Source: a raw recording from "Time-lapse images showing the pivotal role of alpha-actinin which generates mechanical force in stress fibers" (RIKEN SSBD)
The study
The authors reduce the actin crosslinker alpha-actinin in mouse C2C12 myoblasts with an shRNA against all four isoforms (a knockdown, not a knockout) and compare them with cells expressing a non-targeting shRNA. The dataset holds confocal time-lapse of stress fibers, FRAP of GFP-actin, and migration movies on glass or soft 2.3 kPa polyacrylamide gel.

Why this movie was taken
It is one of many recordings in a single-cell migration assay, not chosen for what it shows. Live knockdown cells were seeded sparsely on fibronectin-coated glass and grown overnight. Grey is phase contrast (Nikon BioStation IM, 37 C, 5% CO2); there is no fluorescence, so neither alpha-actinin nor actin is labelled. Single panel, 25 frames 10 min apart, 0 to 240 min; 0.441 µm per pixel, field 353 x 265 µm. No stimulus or drug is recorded. One of 7 focal planes (2 µm apart) is shown throughout, with fixed contrast and no drift or background correction. Bright halos can clip; stationary blurred rings and whole-field brightness changes are probably instrumental (inferred).

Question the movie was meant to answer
How do alpha-actinin knockdown myoblasts move and change shape on glass over 4 h, for comparison with control cells and with soft gel?

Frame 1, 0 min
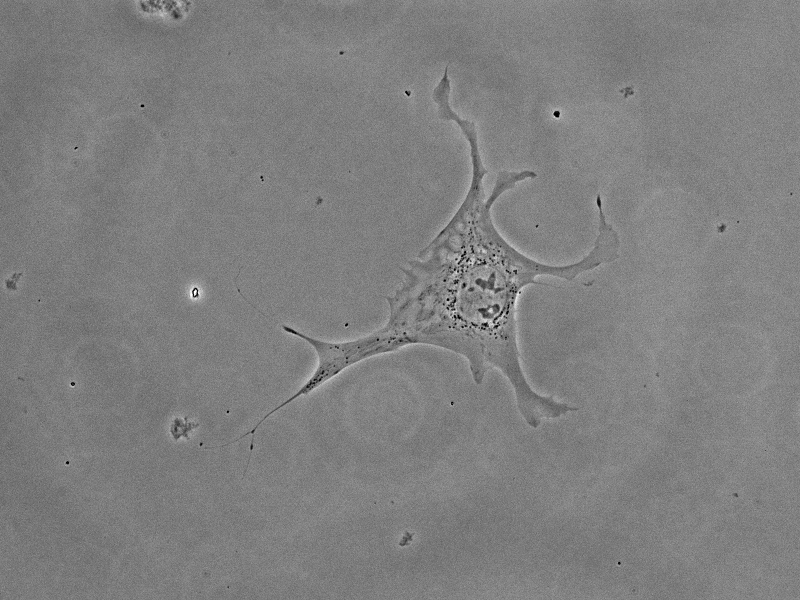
A single C2C12 myoblast crawls on stiff, fibronectin-coated glass. Such a cell normally pushes its edge out by actin polymerisation, grips fibronectin through integrin adhesions, and pulls with myosin on actin bundles until its rear lets go. Alpha-actinin crosslinks actin filaments in stress fibers and helps couple them to adhesions. The assay asks how a cell with less of it, though not necessarily none, balances protrusion, grip and retraction.

At the start this cell is well spread but has no single dominant front. It reaches roughly 180 µm from tip to tip and holds the glass through several arms, some ending in thin, flattened fans that are probably lamellipodial. The smooth, inward-curved edges between arms suggest that contractile tension still pulls between discrete anchorage points, although force and adhesions are not visible here. The longest arm tapers into fine threads stretched along the glass, which look like retraction fibers, so that side has probably been withdrawing.

The interphase nucleus shows dense nucleoli and lies in the central body, ringed by dark granules, probably lysosomes or lipid droplets; pale vacuole-like bodies lie beside it. One frame cannot show direction of travel, nor whether this branched shape results from the knockdown, since myoblasts can be multipolar anyway.

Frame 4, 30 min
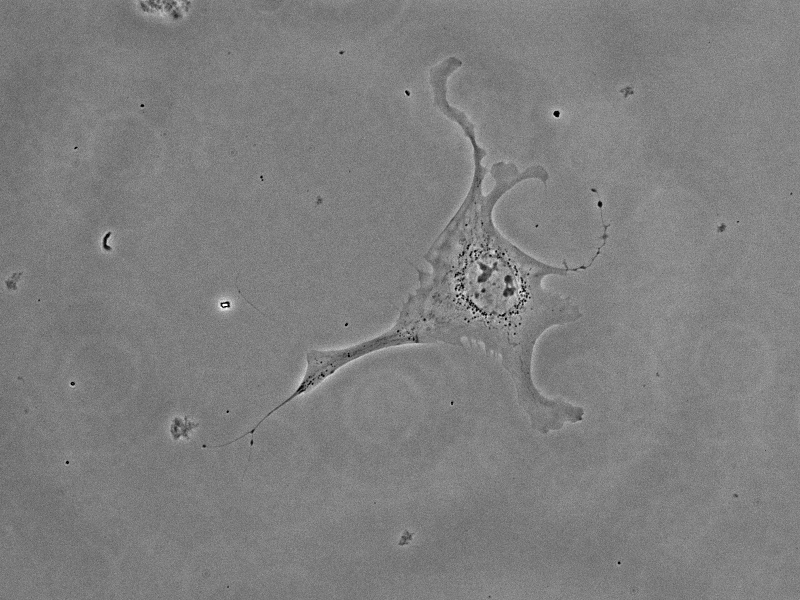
The myoblast is rebuilding its edge piece by piece, swapping one protrusion for another instead of committing to a single front. Within the first 10 minutes the fan on the arm opposite the long tail collapses to a beaded thread still stuck to the glass, so cytoplasm withdrew faster than all its adhesions released. Beside it, new lamellipodia bud from the previously smooth edge and merge by 20 to 30 min into a broad sheet, probably pushed by branched actin. The lower arm's fan also shrinks at 10 min, then re-spreads.

On the long arm the side branch shortens gradually, by roughly 15 µm, leaving its fine thread behind, which supports the earlier reading of a withdrawing tail. The nucleus moves only a few µm away from it, but its nucleoli change position steadily, suggesting it is rotating, perhaps driven by shifting cytoskeletal forces. Protrusion and retraction clearly persist in this knockdown cell; whether they are unusually fast needs controls.

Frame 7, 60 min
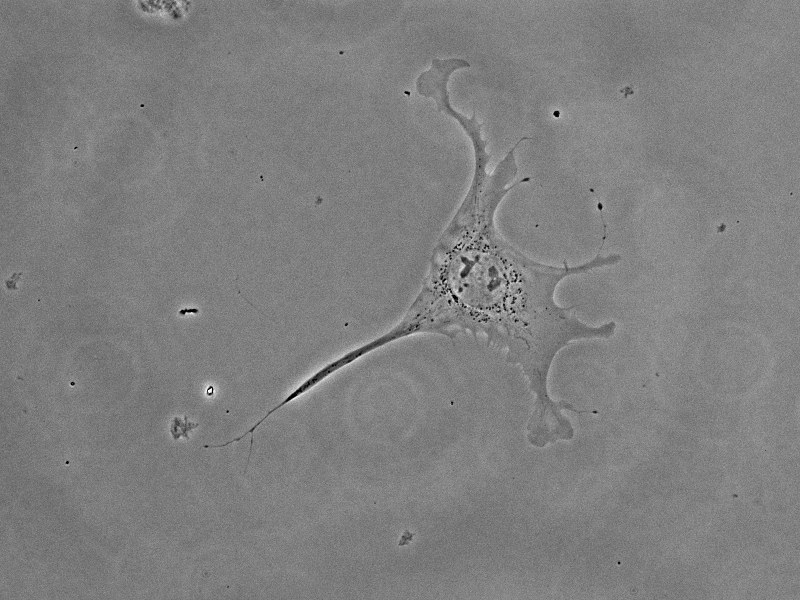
The myoblast is becoming more lopsided, with a slender tail and several competing protrusions opposite it, but it is not yet travelling. The tail's side branch is fully withdrawn by about 60 min, leaving a straight, thick cord whose end thread stays fixed to the glass. The cord has not shortened: its thick part reaches several µm farther along that thread, so cytoplasm has probably been repacked along a line of tension without release of the end anchor.

On the opposite side, the broad sheet narrows into an advancing arm, while a new lobe grows at the base of the old retraction thread and passes it by 60 min. The lower arm's fan collapses to a thread by 40 min, then regrows beside it, suggesting local reuse of actin and adhesion sites. The nucleus shifts about 5 µm away from these protrusions, toward the smooth edge between the tail and the upper arm. That undoes only the sideways part of its earlier movement, so it is being jostled between arms, not drawn down the tail. Its nucleoli barely turn further, so the suspected rotation was not sustained.

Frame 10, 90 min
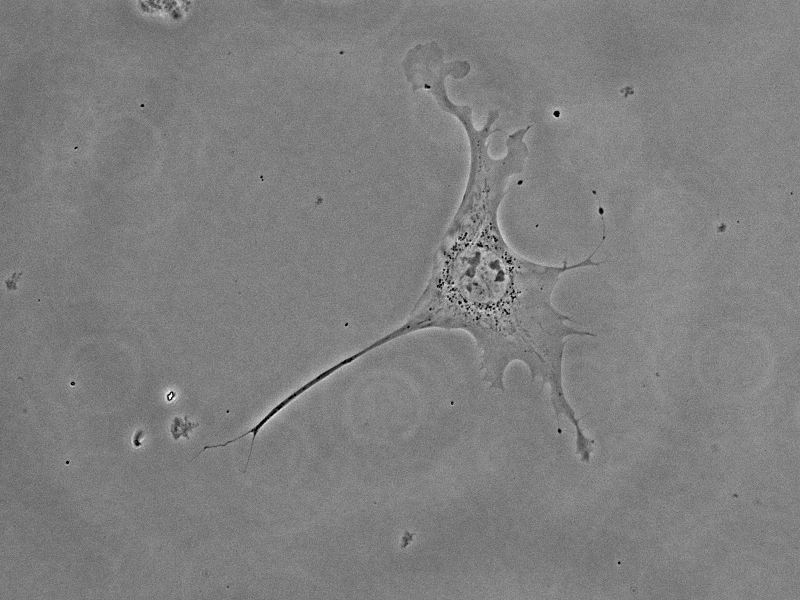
The myoblast keeps trading protrusions, with the advantage shifting to the upper arm, yet its nucleus moves only about 2 µm. The upper arm's fan narrows at 70 min, then spreads several µm beyond its old edge. A particle touching it is carried about 9 µm toward the fan's base, mostly by 80 min, as rearward actin flow beneath linked membrane could do; simple dragging is possible. Dark organelles now line this arm.

The two blunt arms beside the nucleus shrink to spikes. The lower arm's fan contracts by 70 min into a thick stub, respreads beside it by 80, then narrows, leaving an apparently detached bead. A new lobe next to it also peaks at 80 min and recedes.

The long arm is not simply withdrawing, as earlier notes suggested: its thick part moves about 20 µm outward to the thread's fork while the shaft thins, so cytoplasm is probably being redistributed along a still-anchored process.

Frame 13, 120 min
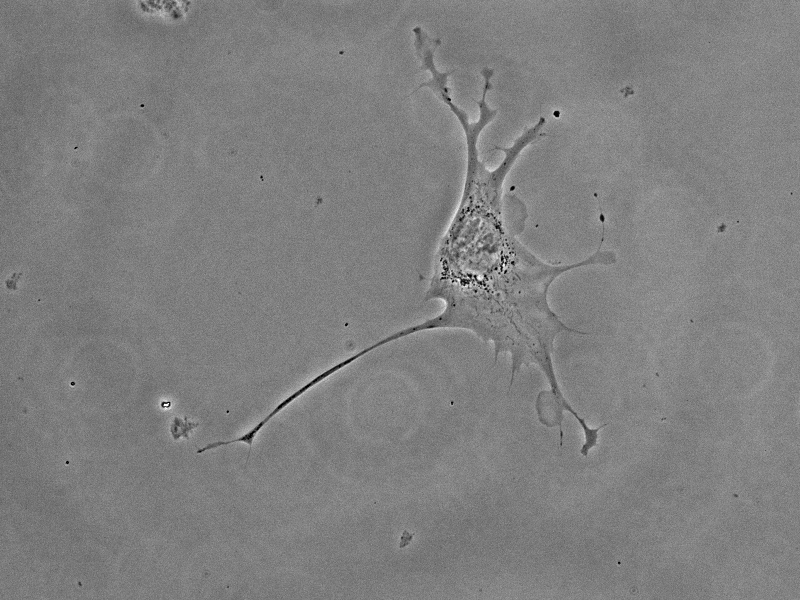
The nucleus is now both moving and changing inside. It shifts about 14 µm toward the upper arms, mostly by 110 min, the first sustained displacement in this movie. Its nucleoli, still dense at 90 min, begin to pale by 100 min and are faint by 110 min; by 120 min mottled, strand-like texture fills the nucleus. This probably reflects chromatin condensing and nucleoli disassembling in prophase, so the early "interphase" label may no longer hold. A nuclear tilt or focus change could contribute, though the surrounding granules stay sharp, and the cell has not rounded.

The granules collect on the nucleus's trailing side, and a notch opens where the tail joins the body. The tail's far end remains anchored, so the body is moving while still tethered.

Meanwhile protrusions keep turning over: the upper fan collapses by 100 min, respreads by 110, then narrows into a longer branch. The lower arm repeatedly reshapes, and a new lamellipodium spreads beside the nucleus by 120 min.

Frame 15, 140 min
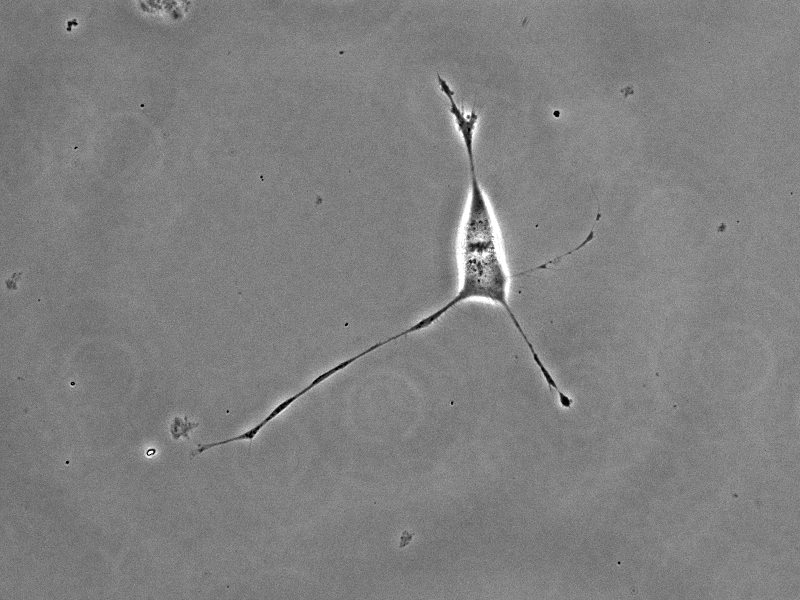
The myoblast has entered mitosis and is now probably at metaphase. A dense bar about 10 µm long crosses the body, consistent with chromosomes aligned at the spindle equator. This supports the prophase reading at 120 min and makes nuclear tilt or defocus an unlikely explanation. At 130 min the nuclear outline is already hard to trace and dark granules crowd closer to the condensed chromatin, so the envelope may have been breaking down by then. No plate is visible at that point, so alignment was probably completed within the following 10 minutes.

The body narrows by 130 min as the lamellipodium beside the nucleus disappears, then contracts abruptly by 140. Its intense halo indicates thickening, as expected when mitotic signalling dismantles adhesions and the actomyosin cortex stiffens. Rounding is incomplete, however: the tapered body stays tethered by beaded processes. The tail straightens between its anchor and the body, suggesting tension, while the upper and lower tips retreat about 20 µm.

The plate lies across the long axis, implying a spindle along it. In other cells, retraction fibers help guide this orientation [PMC7614879]. Whether the knockdown limits rounding needs controls.

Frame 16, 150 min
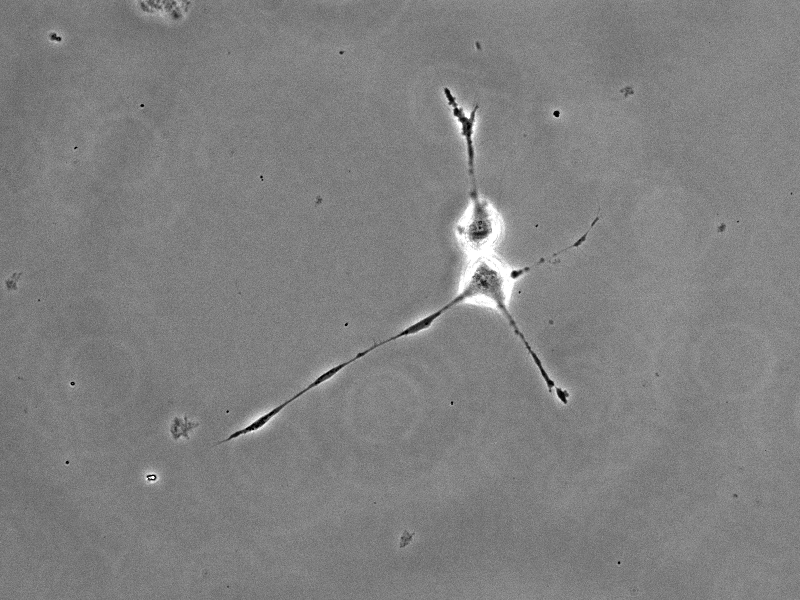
The myoblast has gone through anaphase and is now well into cytokinesis, with two lobes joined at a deep waist close to where the plate lay. This confirms the metaphase reading and the predicted long-axis spindle. The upper lobe holds a compact bar, probably one chromosome set, about 6 µm from the old plate. The lower lobe's chromosomes are hard to tell from its granules. A RhoA-driven actomyosin ring probably made the furrow; the halo hides any remaining bridge.

Cleavage clearly proceeds despite the knockdown. In NRK cells, lowering alpha-actinin is reported to speed furrowing, but 10-minute sampling of one cell cannot test that here.

The daughters inherit the processes unequally: the upper lobe is rounder and keeps the upper arm, while the lower stays pulled into a triangle between tail and lower arm. The tail's thick end has drawn in about 14 µm, but a faint thread still runs on from it along the old track. Cytoplasm has therefore drained from the end of the process, and this alone does not show that its anchor let go. The thin side process becomes more beaded, with a blob at its base.

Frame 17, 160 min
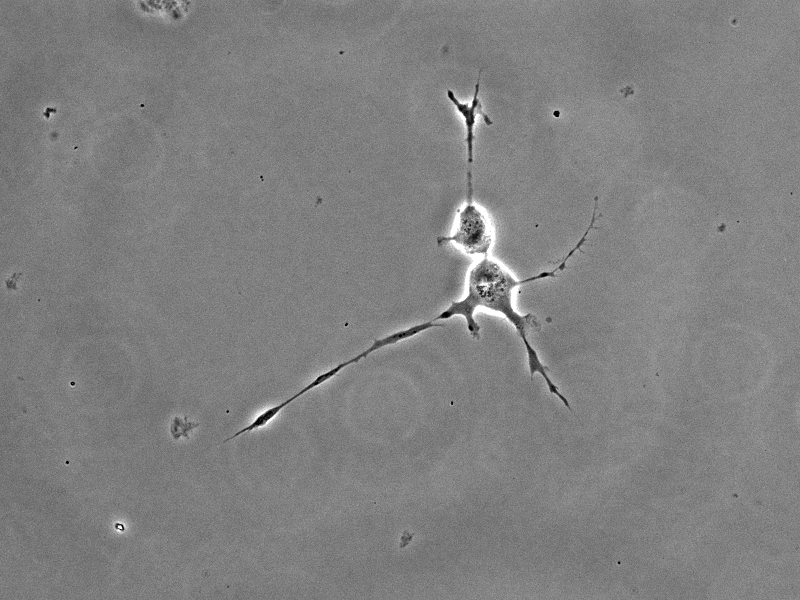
The daughters are leaving mitosis and respreading while still held close together. Both bodies broaden and their halos thin, consistent with flattening as mitotic cortical tension falls and adhesion resumes. The furrow has narrowed to a short neck, probably an intercellular bridge; the halo obscures whether it is continuous, so abscission cannot be judged. A compact dark mass lies in each daughter and is probably its chromatin, but no nuclear outline can be made out among the granules.

Respreading largely reuses the inherited arms, as in other cultured cells whose daughters spread back along the mother's retraction fibers [PMC7614879]. On the lower daughter, the beaded side process fills back into a continuous, spiky strand whose tip reaches about 7 µm farther, so its beading was reversible. Cytoplasm broadens the bases of the tail and lower arm, where a stub and a ruffled lamella emerge. The tail's visible end still recedes by about 4 to 6 µm, so its far end goes on draining while its base refills. The upper daughter grows a short side process and its arm rebranches, although the arm's shaft near the body becomes very thin. Rapid protrusion after division evidently persists despite the knockdown.

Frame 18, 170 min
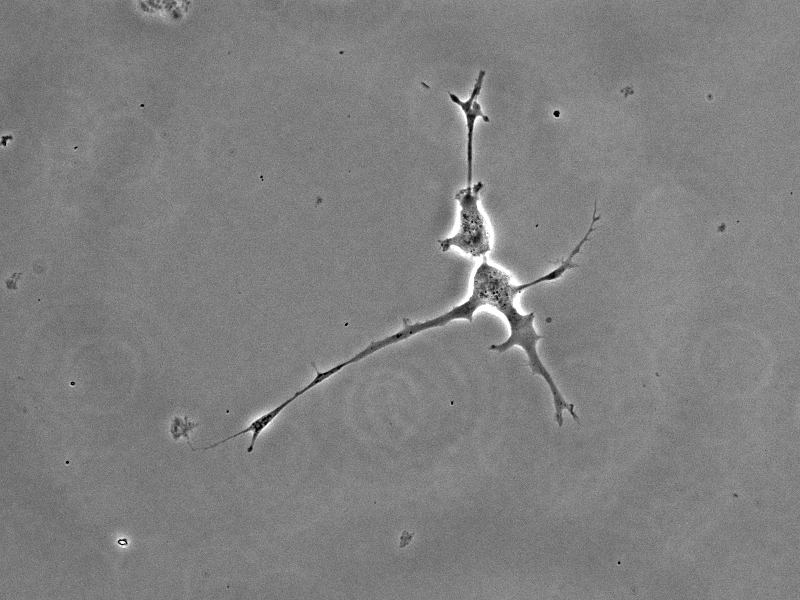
Both daughters are flattening and rebuilding cytoplasm along their inherited arms, but have not yet moved apart. The upper daughter elongates about 7 µm toward its arm and pushes out two small ruffled lobes at the arm's base. The arm's shaft, very thin at 160 min, becomes a continuous dark cord, so that thinning was reversible and the anchored tip could be reused.

In the lower daughter, beads along the tail largely merge into a smoother, thicker cord, probably as cytoplasm flows back from the flattening body. A thread again runs about 14 µm past the tail's last visible end, along the line the tail's end held before division, and a side prong reappears where the old fork's second fiber lay. Both are more likely old retraction fibers refilling than new filopodia, so the anchors probably survived mitosis with too little cytoplasm to see. The stub beside the tail shrinks to a spike, while the lower arm widens, sprouts a side process and forks at its end. Several sites thus protrude at once, with no dominant front yet.

A narrow, pale connection still appears to join the daughters, so abscission is probably incomplete. Nuclei remain indistinct.

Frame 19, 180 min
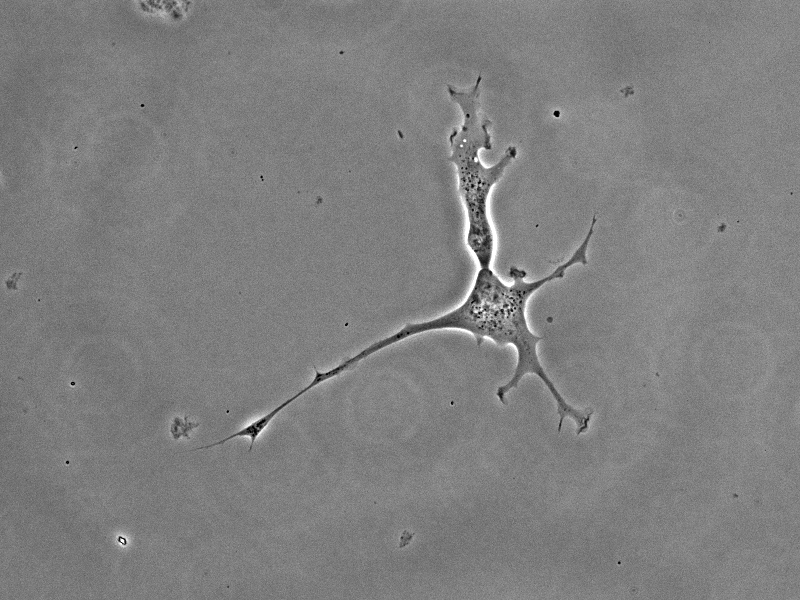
The daughters have flattened sharply, and the upper one has become polarised, pouring its body into the inherited arm away from its sister. Its cord-like shaft has widened into a broad band over roughly 35 µm; small granules fill the first 15 µm or so of it, and it ends in a thin lamella with curled ruffles and a new side branch. Its earlier lobe near the neck is gone. Bright vesicles behind the ruffles may be macropinosomes. A mottled, rounded region near the neck is probably the reforming nucleus, left at the rear.

The lower daughter stays multipolar. Its granular centre shifts about 10 µm toward the lower arm as the body broadens, a ruffle rises at the side process's base, and that process's tip retreats about 5 µm. The tail tip holds.

With the halos thinner, the daughters' dark tips meet directly at the neck. They remain in contact, but whether cytoplasm is still continuous there cannot be resolved. Extension away from the sister could help pull the bridge apart, as proposed for fibroblasts, although in HeLa cells high bridge tension delays abscission [PMC9730121].

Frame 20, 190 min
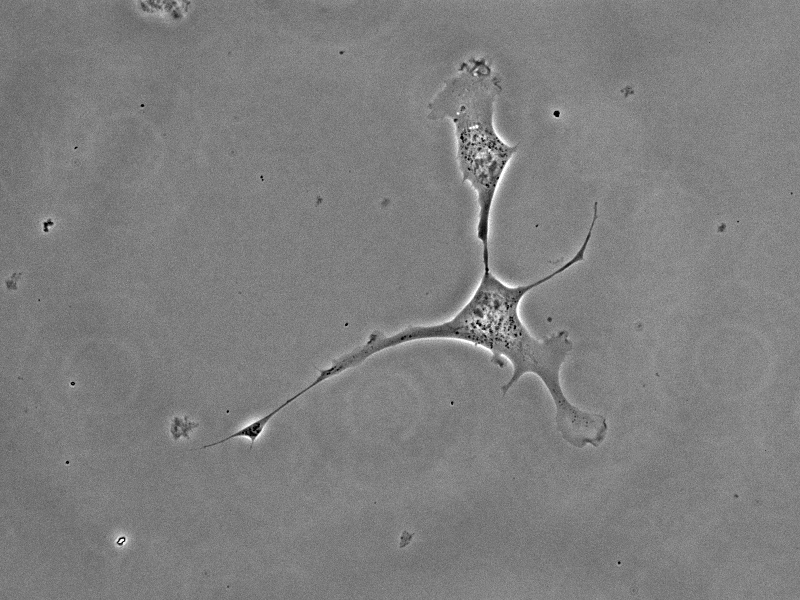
The upper daughter is now migrating away from its sister, bringing its cell body along behind the front it built at 180 min. Its arm tip opens into a broad, ruffle-capped lamella, the side branch withdraws to a spike, and the granule-rich body gathers behind the front. If the mottled region near the neck was its nucleus, as suggested earlier, that nucleus moved about 30 µm in 10 minutes, probably through actomyosin pulling or rear contraction.

The vacated rear narrows to a cord and then a thin strand ending in a dark dot at the sister. The dot could be a midbody, but this may equally be a trailing tail, so abscission remains unresolved.

Dark, nucleolus-like masses now show in both daughters, suggesting nuclei rebuilding after mitosis. The lower daughter barely moves: its lower arm re-spreads into a terminal fan and a new side lamella, the ruffle beside its side process disappears, and its tail tip holds.

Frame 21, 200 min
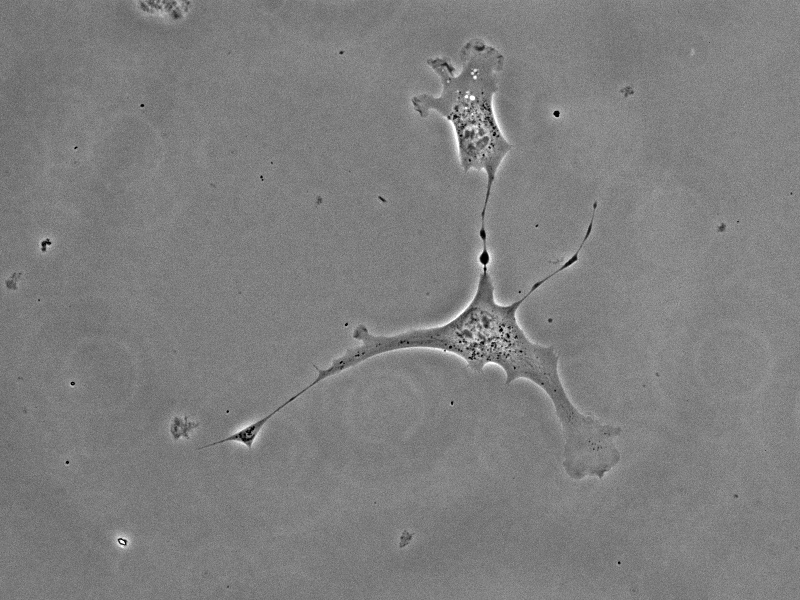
The upper daughter is still crawling away from its sister, but its nucleus advances only about 12 µm, well below the jump inferred for the previous interval. Its front moves roughly 8 µm while the broad lamella splits into three ruffled lobes, so the leading edge is less unified. Larger bright vesicles gather behind it, consistent with macropinosomes.

Behind the body, the cord drains to a thread carrying two beads, the larger about 6 µm long. Cytoplasm probably pearled as membrane tension rose and internal support fell. The small dark dot stays at the sister's tip, separate from the new beads. That fits a midbody, but the strand still looks continuous and abscission cannot be judged.

The lower daughter now shifts too: its nucleus moves about 7 µm away from the neck, stretching that corner into a cone. Its lower arm's fan spreads about 14 µm farther as neighbouring lamellae shrink, hinting at a dominant front. The side process beads again, and its tip and the tail's hold. Clearer nucleoli support nuclear rebuilding.

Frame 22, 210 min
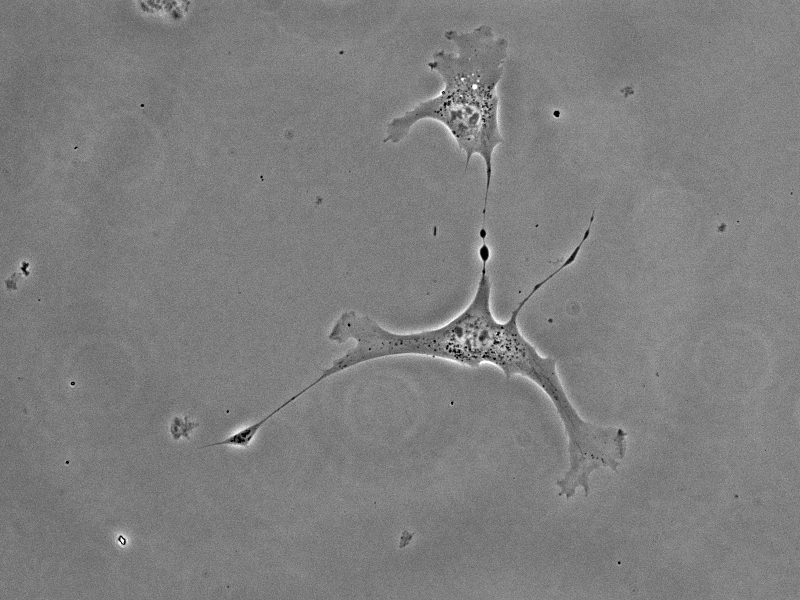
The upper daughter keeps crawling away, but its nucleus advances about 10 µm, roughly the last interval's pace, so the fast release inferred at 190 min was brief. Its middle lobe recedes while the front re-spreads into one broad lamella. A side lobe becomes a roughly 20 µm arm swinging sideways and rearward, so a second protrusion now competes with the front. Fewer bright vesicles remain, as expected if macropinosomes shrink or fuse.

The trailing strand drains further, leaving only a faint thread between its beads. The larger bead slides about 2 µm away from the sister while the small dot stays on the sister's cone tip, which strengthens the separation of pearled tail from possible midbody. No break is visible.

The lower daughter's nucleus shifts another 5 µm or so from the neck, but the dominant front suggested at 200 min now looks doubtful: the lower fan splits into two lobes, and a lamella spreads from the tail's flank, granules following. The beaded side process withdraws several µm, leaving a fine thread.

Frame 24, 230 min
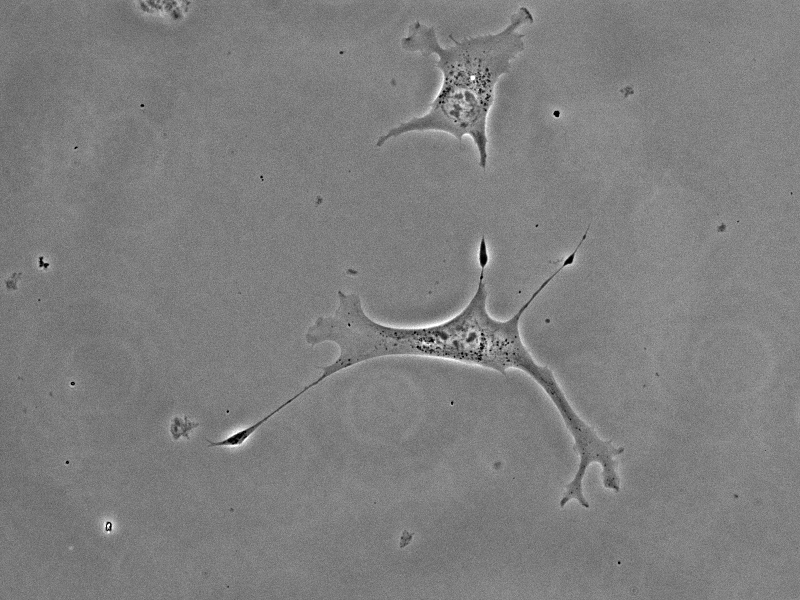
The daughters have now apparently separated, and the break lies in the upper daughter's drained tail. At 220 min a faint thread still crosses from its rear to the beads, and by 230 min none is resolved. The two beads have become one spindle-shaped remnant, probably by fusing as the cut end recoiled, and it stays attached to the sister through the small dot. If that dot is the midbody, the sister keeps a piece of upper-daughter cytoplasm, and separation came by tail rupture, not necessarily by abscission at the midbody.

The upper daughter does not spring forward. Its nucleus advances only about 5 µm, mostly by 220 min, suggesting its rear remains anchored. Its broad front splits into two opposed arms.

The lower daughter shifts its advantage to the tail's flank: that lamella spreads about 10 µm and the nucleus follows roughly 6 µm, while the lower arm's fan collapses into a narrow fork. Its side process gathers cytoplasm into one bead as its tip retreats.

